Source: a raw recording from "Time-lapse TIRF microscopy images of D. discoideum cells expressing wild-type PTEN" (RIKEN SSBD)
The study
PTEN, a PI(3,4,5)P3 phosphatase, shuttles between cytoplasm and plasma membrane. The archive holds one field each of wild-type PTEN and seven mutants (PTEN1 to PTEN7) with progressively less positive charge in the c-alpha-2 helix of the C2 domain, plus one 8-frame close-up.

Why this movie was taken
It is the PTEN6 field (number from the file name) of this comparison series. Living Dictyostelium discoideum, starved 4 h (cAMP pulses in the last 3 h) and under agarose, express PTEN6-Halo labelled with tetramethylrhodamine. Grey is dye fluorescence in TIRF at the glass-facing membrane; small spots within a cell are labelled molecules. A spot can vanish by unbinding, blinking or bleaching; spots outside cells are probably dye or debris. Single panel, 233 consecutive frames, 33 ms apart, 2.23 to 9.97 s of the recording; earlier frames are omitted because of a fading glow, a trace of which may remain. Listed scale 0.033 µm per pixel, unverified, perhaps twofold too small. No stimulus, drug or gradient is recorded. Smoothed, frame-median background subtracted, fixed contrast, no bleaching correction; brightness is not comparable between movies. The bright top band and dark left margin are probably artefacts.

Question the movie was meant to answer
Where do PTEN6 molecules appear at the membrane, how long do they stay, and do they move?

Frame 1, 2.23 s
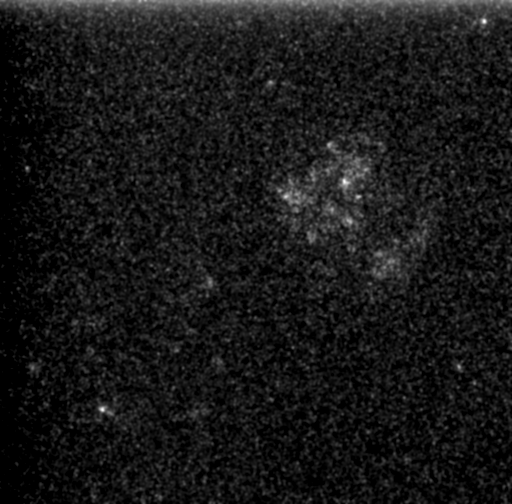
Starved Dictyostelium cells keep their membrane signalling polarised partly through PTEN, which removes the 3-phosphate from PI(3,4,5)P3 to yield PI(4,5)P2. In other work, PTEN cycles between cytosol and membrane, is depleted from PI(3,4,5)P3-rich fronts and is enriched at the sides and rear, so where it docks and for how long helps set where PI(3,4,5)P3 can accumulate. Docking uses an N-terminal PI(4,5)P2-binding motif and positively charged surfaces of the C2 domain, which face the acidic inner leaflet. PTEN6 has lost positive charge in the c-alpha-2 helix, so its visits might be rarer or shorter; this movie alone, without wild type, cannot establish that.

At the start, PTEN6 is near the basal membrane of what is probably one cell, whose footprint shows as mottled, uneven fluorescence with a few brighter spots, candidate bound molecules or several close together. A dimmer patch beside it could be a neighbouring cell or another contact of the same one. The haze between spots may be cytosolic PTEN6 within the evanescent field, molecules too fast to resolve, or residual glow. Isolated spots far from these footprints are probably dye. Front and rear cannot be assigned, and one frame gives neither dwell time nor motion.

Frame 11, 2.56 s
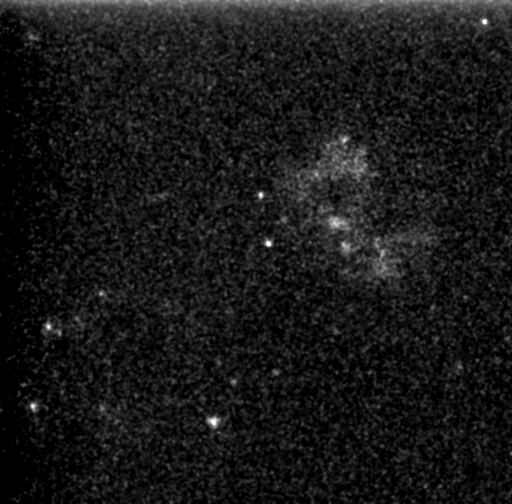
PTEN6 is visiting the basal membrane briefly and repeatedly while the contact area itself stays in place. Over 0.33 s a crawling Dictyostelium cell would typically move well under 0.1 µm, so the mottling that reshuffles between frames probably reflects molecules arriving, leaving and diffusing, plus noise, rather than cell movement.

The longest candidate lies just inside the upper part of the main footprint. A small spot keeps one position from 2.23 to 2.53 s, dims at 2.30 s, is undetectable at 2.40 s and is gone by 2.56 s. Returning to the same point suits one blinking, immobile fluorophore better than several separate dockings. Another, in the smaller patch, appears at 2.40 s, holds its place through 2.53 s and fades by 2.56 s. Each could be docked PTEN6 or dye beneath the cell. A bright spot at 2.33 s in the main footprint is shorter, with no match in place at 2.30 or 2.40 s.

At 2.53 s the signal of the main footprint briefly forms a loose ring, lost by 2.56 s. One exposure cannot separate a gap in docking from chance.

The isolated spot far from the cell stays bright and fixed, so drift does not explain the reshuffling. The two sharp spots just outside the main footprint at 2.56 s are probably dye.

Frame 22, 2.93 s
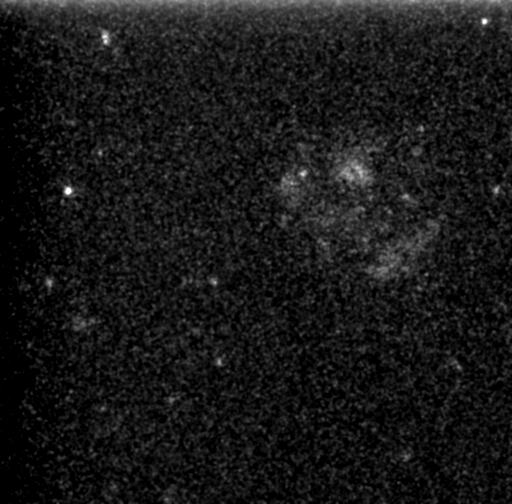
PTEN6 keeps sampling a basal contact that holds its place, and this stretch brings a candidate back to a place already used. In the part of the footprint called the smaller patch, a sharp spot, absent at 2.70 s, appears by 2.76 s, stays fixed through 2.86 s and is gone by 2.90 s. It sits within about 0.1 µm of the spot seen there from 2.40 to 2.53 s. A fresh molecule choosing the same point is possible if there is a local docking site, but one immobile fluorophore that went dark for about 0.2 s explains it at least as well. It may be held PTEN6 or dye beneath the cell, and apparent dwells here could therefore be cut short by blinking. Another spot, at the main footprint's edge, shows at 2.80 s but not at 2.76 or 2.86 s. Free cytosolic protein would blur away within a frame.

Two broad regions stay brighter while single spots turn over, probably through closer contact with the glass or more frequent visits. At 2.70 s the fluorescence links them into one rounded outline, so the smaller patch is probably part of the same cell rather than a neighbour.

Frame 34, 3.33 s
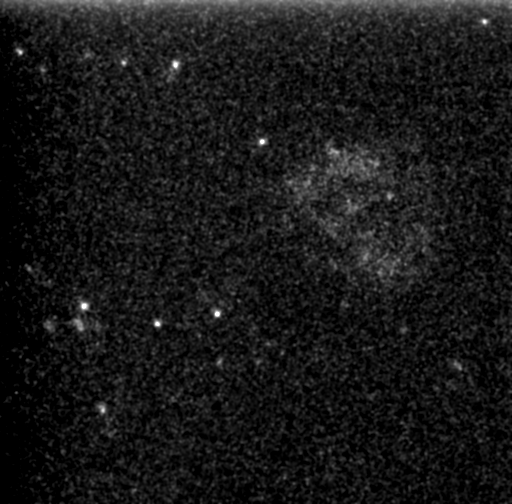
PTEN6 keeps turning over at the basal membrane, and this stretch gives the first hint that bound molecules may drift sideways. Along the inner edge of the upper bright region, a compact spot is present at 3.06 s, and a similar one lies slightly nearer the footprint's centre at 3.13 s, with none distinct there by 3.20 s. Another pair appears near the lower-left margin at the same times. Each could be one molecule diffusing in the lipid bilayer while its C2 domain stays docked, or two separate arrivals. A sharp spot at the left margin at 3.26 s has no match at 3.20 or 3.33 s, so it could be a short visit or dye.

The upper and lower regions remain in one rounded outline, supporting a single cell that has barely moved. Outside it, a fixed spot on the far left that had lasted only about 0.25 s disappears between 3.13 and 3.20 s, probably by bleaching, blinking or detachment. Dye loss could therefore also end an apparent PTEN6 dwell. Several new sharp spots outside by 3.33 s are probably dye.

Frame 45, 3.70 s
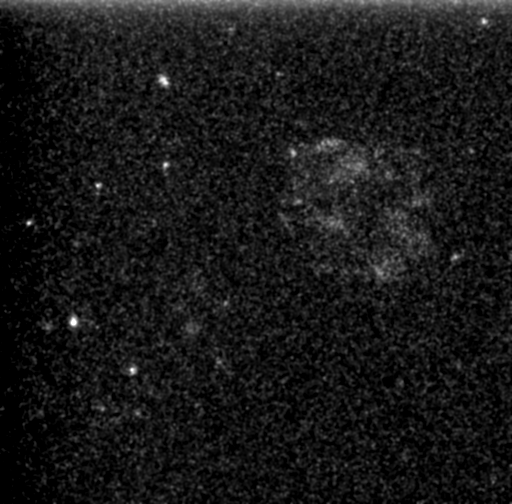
PTEN6 keeps making short visits to the basal membrane, and most of the molecules in this stretch are gone from their spot within about 0.1 s. The sharpest candidate inside the footprint appears in the upper region at 3.50 s. It is absent at 3.46 s, dimmer in the same place at 3.53 s and gone from it by 3.56 s, when a spot lies to one side, which at 3.60 s is as bright as the first had been and is gone by 3.63 s. One molecule would have had to jump about 0.4 µm (perhaps twice that, given the uncertain scale) within a frame. The fastest diffusing state measured for a catalytically inactive PTEN in these cells, about 0.7 µm²/s [PMC3542079], would typically cover about 0.3 µm. A separate arrival, or dye beneath the cell, is therefore at least as likely as sliding along the bilayer. Another sharp spot, near the lower region at 3.40 s, is gone by 3.46 s.

Two isolated spots outside the cell stay fixed much longer, one throughout and one through at least 3.56 s. Bleaching therefore need not be this fast, so some short visits probably end by unbinding or lateral escape, although dye on glass may blink differently.

The upper and lower regions keep their diffuse signal while single spots turn over, and the outline barely shifts, so no front or rear has emerged.

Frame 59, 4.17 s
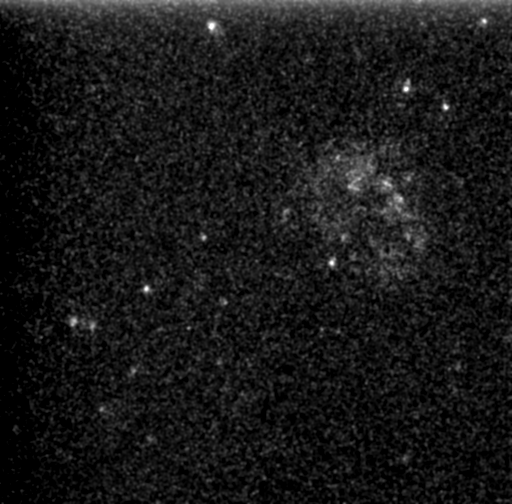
PTEN6 is still exchanging quickly at a basal contact that holds its place, and the brightest arrivals are among the shortest. At 3.86 s two sharp spots stand out inside the footprint, one in the upper region and a brighter one near the centre, with neither distinct at 3.76 s. By 3.93 s the central one has gone from its spot and the upper one has merged into diffuse signal. The central spot's brightness could mean several molecules within one resolution limit, or dye under the cell.

Another candidate lies between the upper and lower regions, on the side away from the left margin. It is visible at 4.07 and 4.10 s, not distinct at 4.13 s, and back in nearly the same place at 4.17 s, joined by neighbouring spots. With that gap, it may be one docked molecule that blinked or two arrivals at neighbouring points, so its dwell cannot be read as continuous. That cluster may be a chance grouping; a local excess of docking sites would need it to recur. Nothing yet marks a front or rear.

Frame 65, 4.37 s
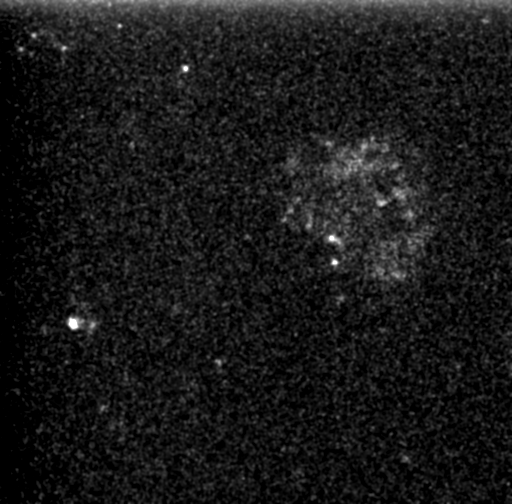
PTEN6 keeps returning to one part of the basal membrane, which strengthens the case for a local preference left open in the last note. Between the upper and lower regions, on the side away from the left margin, one or more bright spots or a compact patch appear in every frame from 4.17 to 4.37 s, although their arrangement changes. More docking lipid there could cause this, but so could closer contact with the glass or a few slowly moving molecules.

The brightest of these spots shifts slightly in the same direction, toward the outer margin, from 4.17 through 4.20 to 4.23 s, and is not distinct at 4.27 s. A spot at the footprint's lower-left edge barely moves, so drift is unlikely; one docked PTEN6 diffusing in the bilayer fits, as do successive arrivals.

That fixed spot lasts the whole 0.2 s, as dye or an immobile molecule would. Just inside it, another appears at 4.33 s and brightens in place by 4.37 s, a new candidate docking.

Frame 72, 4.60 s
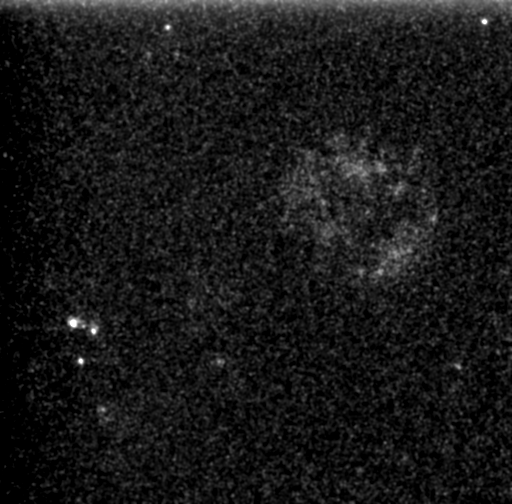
PTEN6, or dye beneath the cell, gives a well-tracked visit at the footprint's lower-left edge. The candidate docking that appeared at 4.33 s is still there in each frame shown through 4.53 s and is no longer distinct by 4.57 s, an apparent dwell of about 0.2 s. It stays nearly in place, then at 4.53 s becomes broader and elongated, with a slight inward shift. A second molecule docking beside it, or the same one moving during the exposure, could produce that, and unbinding, blinking or bleaching could end it. The older fixed spot just outside disappears between 4.47 and 4.50 s.

A dimmer spot on the upper margin, on the side away from the left margin, lasts longer. It flickers but keeps one position from 4.23 to 4.57 s, as an unusually anchored molecule or blinking dye would.

The favoured area between the upper and lower regions holds a row of three spots at 4.40 s, none distinct at 4.43 s, then a weaker spot or patch from 4.50 to 4.60 s. This recurrence modestly supports repeated docking or closer contact there over one lasting cluster. By 4.60 s few sharp spots remain, yet the diffuse regions persist, and no front or rear has emerged.

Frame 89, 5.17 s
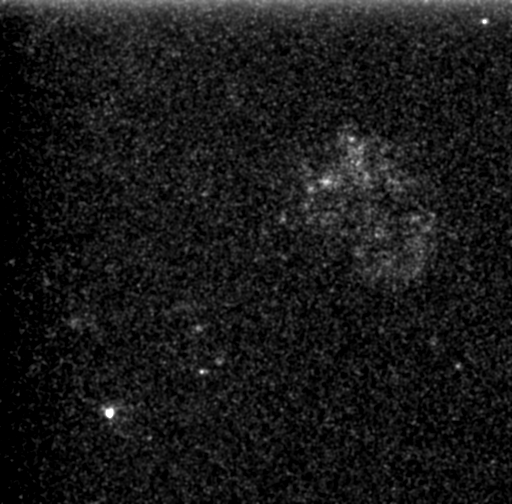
PTEN6 continues to visit the basal membrane briefly, and the favoured area between the upper and lower regions has fallen quiet. A spot persists there in nearly the same place from 4.60 to 4.70 s, then nothing sharp stands out from 4.80 to 5.07 s. By 5.17 s the brightest spots lie instead along the upper region's flank toward the left margin, where one, already visible at 5.07 s, has gained a brighter neighbour. This weakens the idea of a fixed excess of docking sites in that area, though the upper region's soft signal stays the brightest part of the footprint. Chance clustering or short-lived changes in membrane lipid or closeness to the glass fit the shifting spots better.

The dim, flickering spot on the upper margin keeps its position until about 4.80 s, over half a second after it appeared. Such stillness suggests stuck dye or unusually firm anchoring rather than ordinary lipid docking.

Two sharp candidates, at the left margin at 4.70 s and in the lower region at 4.90 s, are each absent from their place about 0.1 s before and after, so each was visible for less than about 0.2 s. Unbinding, lateral movement or dye loss could end them. An isolated spot outside stays fixed throughout, so drift is not responsible. The footprint barely moves, and no lasting front or rear is evident.

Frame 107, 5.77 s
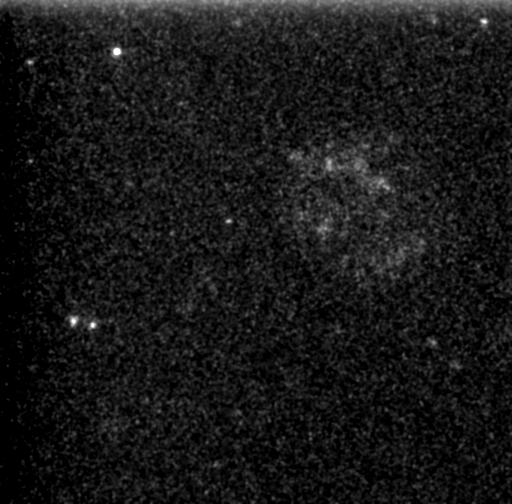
PTEN6 keeps turning over in single spots at a contact area that holds its place, yet its signal stays concentrated in the upper region. From 5.27 to 5.43 s that region brightens to about twice the footprint average, forming an arc of several bright spots at 5.30 s whose pattern changes between frames. Successive dockings with local diffusion fit this, but closer contact with the glass could also favour the region.

Individual visits stay short. The bright neighbours on the upper region's flank at 5.17 s are no longer distinct by 5.27 s. A softer spot lower on that side at 5.27 s and a sharper one at the left margin at 5.37 s are each absent 0.1 s before and after, so each was visible for less than about 0.2 s.

From 5.47 s the spots inside the footprint are mostly weaker and softer. They are probably docked molecules that diffuse during an exposure, or several overlapping. Outside, an intense spot at 5.17 s is also gone by 5.27 s, so the crisp one at the margin could equally be dye.

The upper and lower regions persist, without a clear front or rear.

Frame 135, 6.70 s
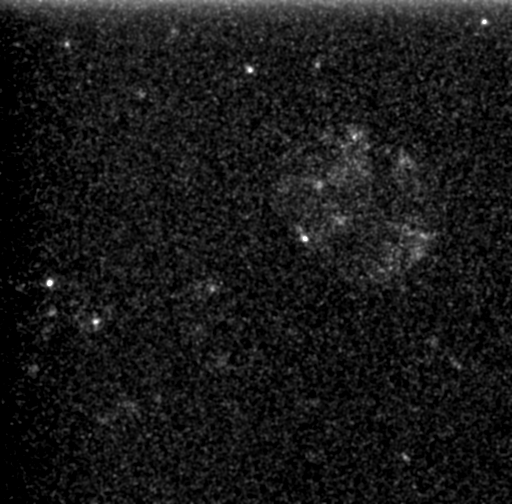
PTEN6 signal now gathers in the upper region more strongly and for longer than before. A compact, soft patch stays in nearly the same position in every frame shown from 5.93 to 6.53 s, at about twice the footprint average, then spreads into weaker diffuse signal by 6.70 s. It lies where the upper region has been brightest since the start, so this is a strengthening of a persistent area rather than a new site. Its breadth and changing internal pattern suit several molecules docking in turn or diffusing locally better than one long-bound molecule. Richer docking lipid there is possible, but so is a closer approach to the glass.

Individual visits remain brief. Two spots between the upper and lower regions, on the side away from the left margin, stand out at 6.23 s but are not distinct in place at 6.07 or 6.40 s, so each lasted less than about 0.33 s. A sharp spot at the lower-left edge appears by 6.67 s and could be PTEN6 or dye. The rounded footprint barely moves, and the patch alone does not identify a rear.

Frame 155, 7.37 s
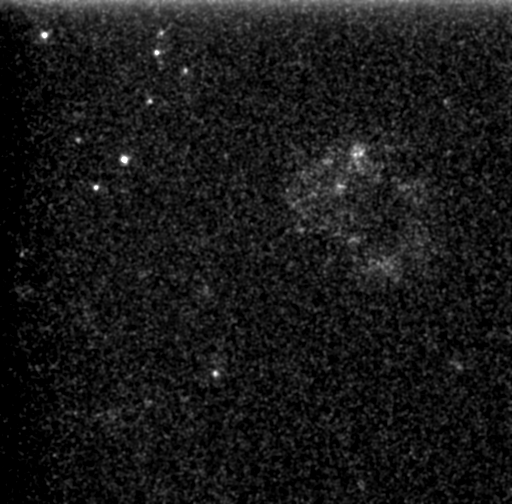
PTEN6 is again concentrated in the upper region of the basal membrane, within the same loosely bounded area as before. Signal there is compact at 6.80 s, spreads into an arc by 6.93 s, brightens into a broad patch by 7.13 s and softens by 7.27 s. A tight double spot at 7.37 s lies slightly to one side and has no match at 7.27 s. This shifting pattern fits successive dockings and local diffusion better than one fixed cluster, although closer contact with the glass could contribute.

The sharp spot at the lower-left edge, present since 6.67 s, stays nearly in place through 6.97 s and then vanishes within one frame. It keeps most of its brightness, falling only modestly from 6.90 s, so the abrupt loss is what one fluorophore bleaching, blinking or leaving would give. At 0.33 s it is among the longest sharp candidates. A much dimmer spot less than half a micrometre away, faint by 6.97 s, then recurs at one position through 7.37 s. Such stillness favours an anchored molecule or stuck dye, and an even sharper spot outside that margin shows only at 6.80 s.

The lower region persists, the outline barely moves, and no front or rear can be assigned.

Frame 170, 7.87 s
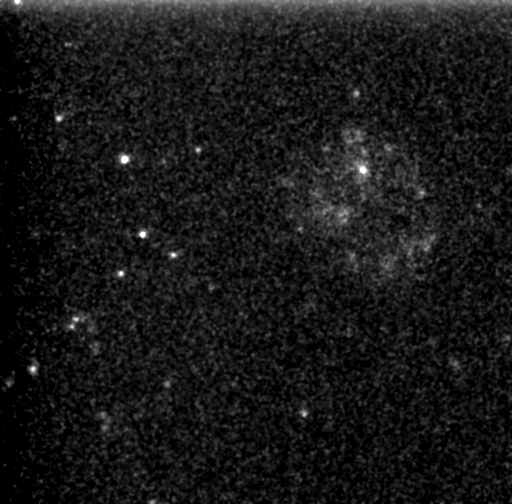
PTEN6 keeps returning to the upper region of the basal membrane, supporting repeated visits to a loosely bounded area over one stable cluster. The double spot at 7.37 s gives way to scattered spots at 7.43 s, returns as a compact pair at 7.47 s and is a diffuse patch by 7.53 s. Signal forms an arc at 7.63 s, weakens at 7.70 s and is compact again by 7.77 s. Docking, unbinding and lateral diffusion fit this, though changing closeness to the glass could contribute.

At 7.87 s one intense spot stands out almost where the compact patch was. A molecule held still there would focus its light this way, but several molecules or dye beneath the cell could too. A softer patch below it holds its place from 7.77 to 7.87 s.

Far from this footprint, toward the lower-left corner, soft fluorescence recurs in nearly one place from 7.53 to 7.87 s, as it had in earlier seconds. Its breadth and fixed position make a second cell's faint contact likely, so not every outside spot need be dye. No front or rear is evident.

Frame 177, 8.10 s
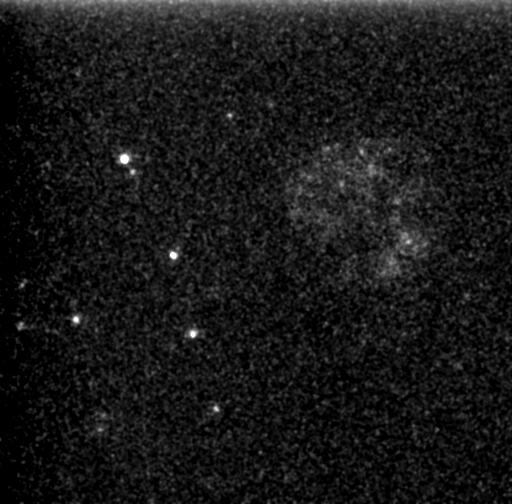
PTEN6, or dye beneath the cell, gives a well-defined visit in the upper region, and docking then shifts back to softer, shorter-lived signal. The intense spot seen at 7.87 s stays in place through 7.97 s, with little change in brightness, and is gone by 8.04 s. It was therefore visible for at least 0.1 s without resolvable movement, as expected for a molecule held at the membrane. However, a sharp spot just outside the footprint brightens by 7.90 s and also vanishes between 7.97 and 8.04 s, so dye can produce a similar life history and abrupt loss does not prove unbinding.

Soft signal remains around the vacated position at 8.04 and 8.07 s, probably from several PTEN6 molecules docking or diffusing nearby, then evens out by 8.10 s. The lower region is now the more prominent, a redistribution too brief to mark a rear. The faint fluorescence toward the lower-left corner recurs in place, modestly supporting a second contact.

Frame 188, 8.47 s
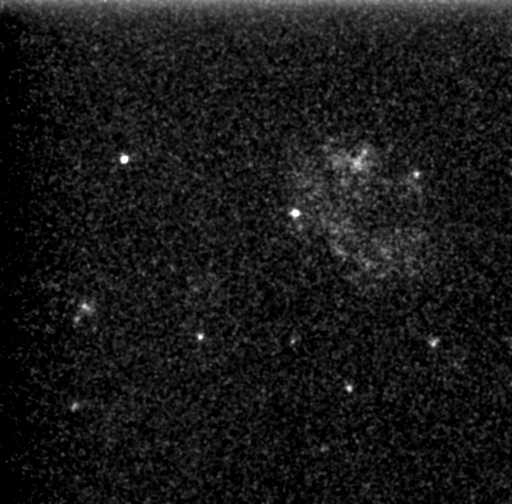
PTEN6, or dye beneath it, now gives another of the longest candidate visits. A spot on the footprint's upper margin, on the side away from the left margin, is absent at 8.17 s, appears by 8.24 s and keeps nearly the same place in every frame shown through 8.47 s. A dwell of at least 0.23 s without resolvable movement fits stable docking, but a spot well outside the footprint shows the same timing and stillness, so dye could equally explain it.

Other visits end sooner. A spot in the upper region's left half stays put from 8.24 to 8.34 s and is not distinct by 8.40 s; two at the lower edge at 8.40 s are gone by 8.47 s. An intense spot at the left margin is new at 8.47 s.

The lower region's prominence fades by 8.24 s, while a compact patch returns to the upper region at 8.47 s. This supports passing shifts in docking or glass contact over a lasting rear.

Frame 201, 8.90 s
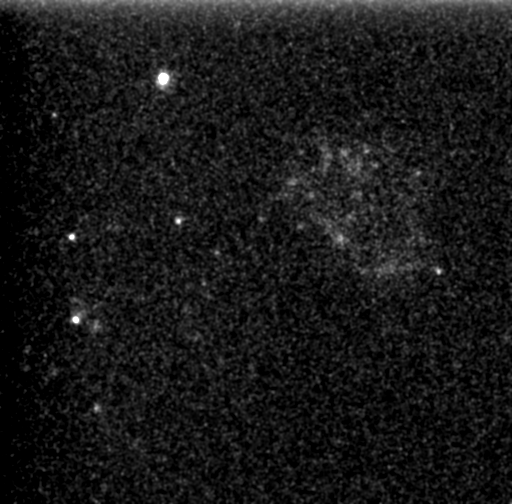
PTEN6 keeps loading one part of the upper region. A compact bright area stands out there at 8.47 s, blurs at 8.54 s, then recurs in nearly the same place from 8.60 to 8.84 s with changing shape, before spreading out by 8.90 s. Successive dockings and short-range diffusion fit this better than one bound molecule, though local closeness to the glass could also favour the spot. Brief sharp spots also flash nearer the footprint's centre, one at 8.50 s and a close pair at 8.57 s.

The candidate on the upper margin, present since 8.24 s, stays put through 8.84 s and is only faint at 8.90 s. At about 0.6 s, it is the longest-lasting sharp spot tracked inside the footprint. Even the slowest diffusing state measured for a catalytically inactive PTEN in these cells, about 0.035 µm²/s [PMC3542079], would typically carry a molecule about 0.3 µm in that time, whereas this one moves less than 0.1 µm after its first few frames. I now favour stuck dye, or an unusually anchored PTEN6, over the simple docking suggested at 8.47 s. A fixed spot far outside, in place since well before this one appeared, is gone by 8.90 s.

The intense left-margin spot ends between 8.54 and 8.60 s. The outline holds, with no front or rear.

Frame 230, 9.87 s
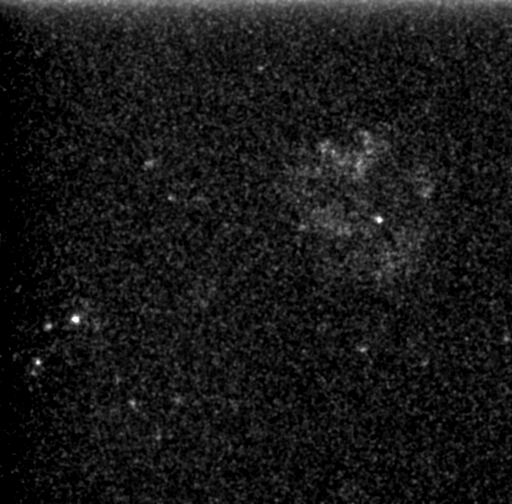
PTEN6 is still exchanging at the basal membrane, and its signal keeps changing pattern within the upper region. It is compact there at 9.20 s, lies along an arc by 9.37 s, and in one exposure at 9.54 s falls into a loose ring, separate from the lower region. The ring is not held in the following frames, and a clearer one formed in nearly the same place at 2.53 s. Dim gaps as deep as this arise repeatedly inside the footprint, so chance spacing of a few docked molecules is enough to explain it. In other work PI(3,4,5)P3-rich areas of membrane exclude PTEN [PMC6203803], but nothing here reports that lipid, and a gap lasting one frame is weak evidence for such an area. By 9.87 s compact spots have returned to the upper region.

A sharp spot between the two regions is new at 9.87 s, with no match at 9.70 s. Outside, an intense spot that had held its place disappears between 9.24 and 9.37 s while other sharp spots come and go, so dye could mimic an arrival. Several small spots toward the lower-left corner at 9.70 and 9.87 s fit a second contact there. The outline holds, with no front or rear.

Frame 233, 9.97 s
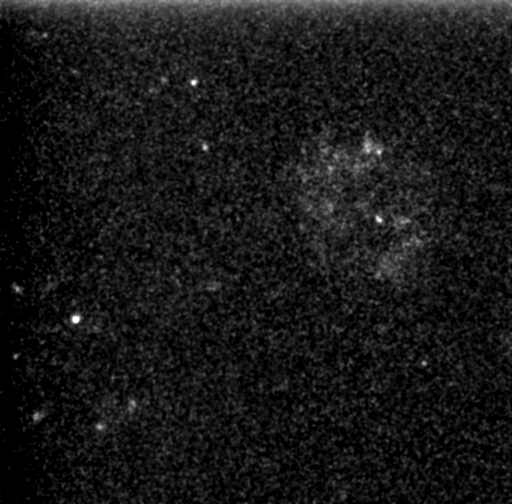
PTEN6, or dye beneath the cell, ends the movie with one steady visit while softer signal around it keeps exchanging. The sharp spot between the two regions stays in place from 9.87 to 9.97 s, finally dimmer and slightly elongated. Its dwell is at least 0.1 s, cut short by the end of recording. An intense spot outside is equally still, so dye remains possible.

In the upper region, the compact spots at 9.87 s become a short band at 9.90 s, spread diffusely by 9.94 s and give a new cluster near the upper margin at 9.97 s. Successive dockings and diffusion fit this.

Overall, PTEN6 appears to still reach the membrane. Single spots shift continually, but the soft signal is brightest in the same upper region from beginning to end. Most candidate visits last about 0.2 s or less, with only ambiguous lateral movement, and the few that last half a second hardly move. Whether the lost charge shortened these visits requires comparison with the wild-type field.

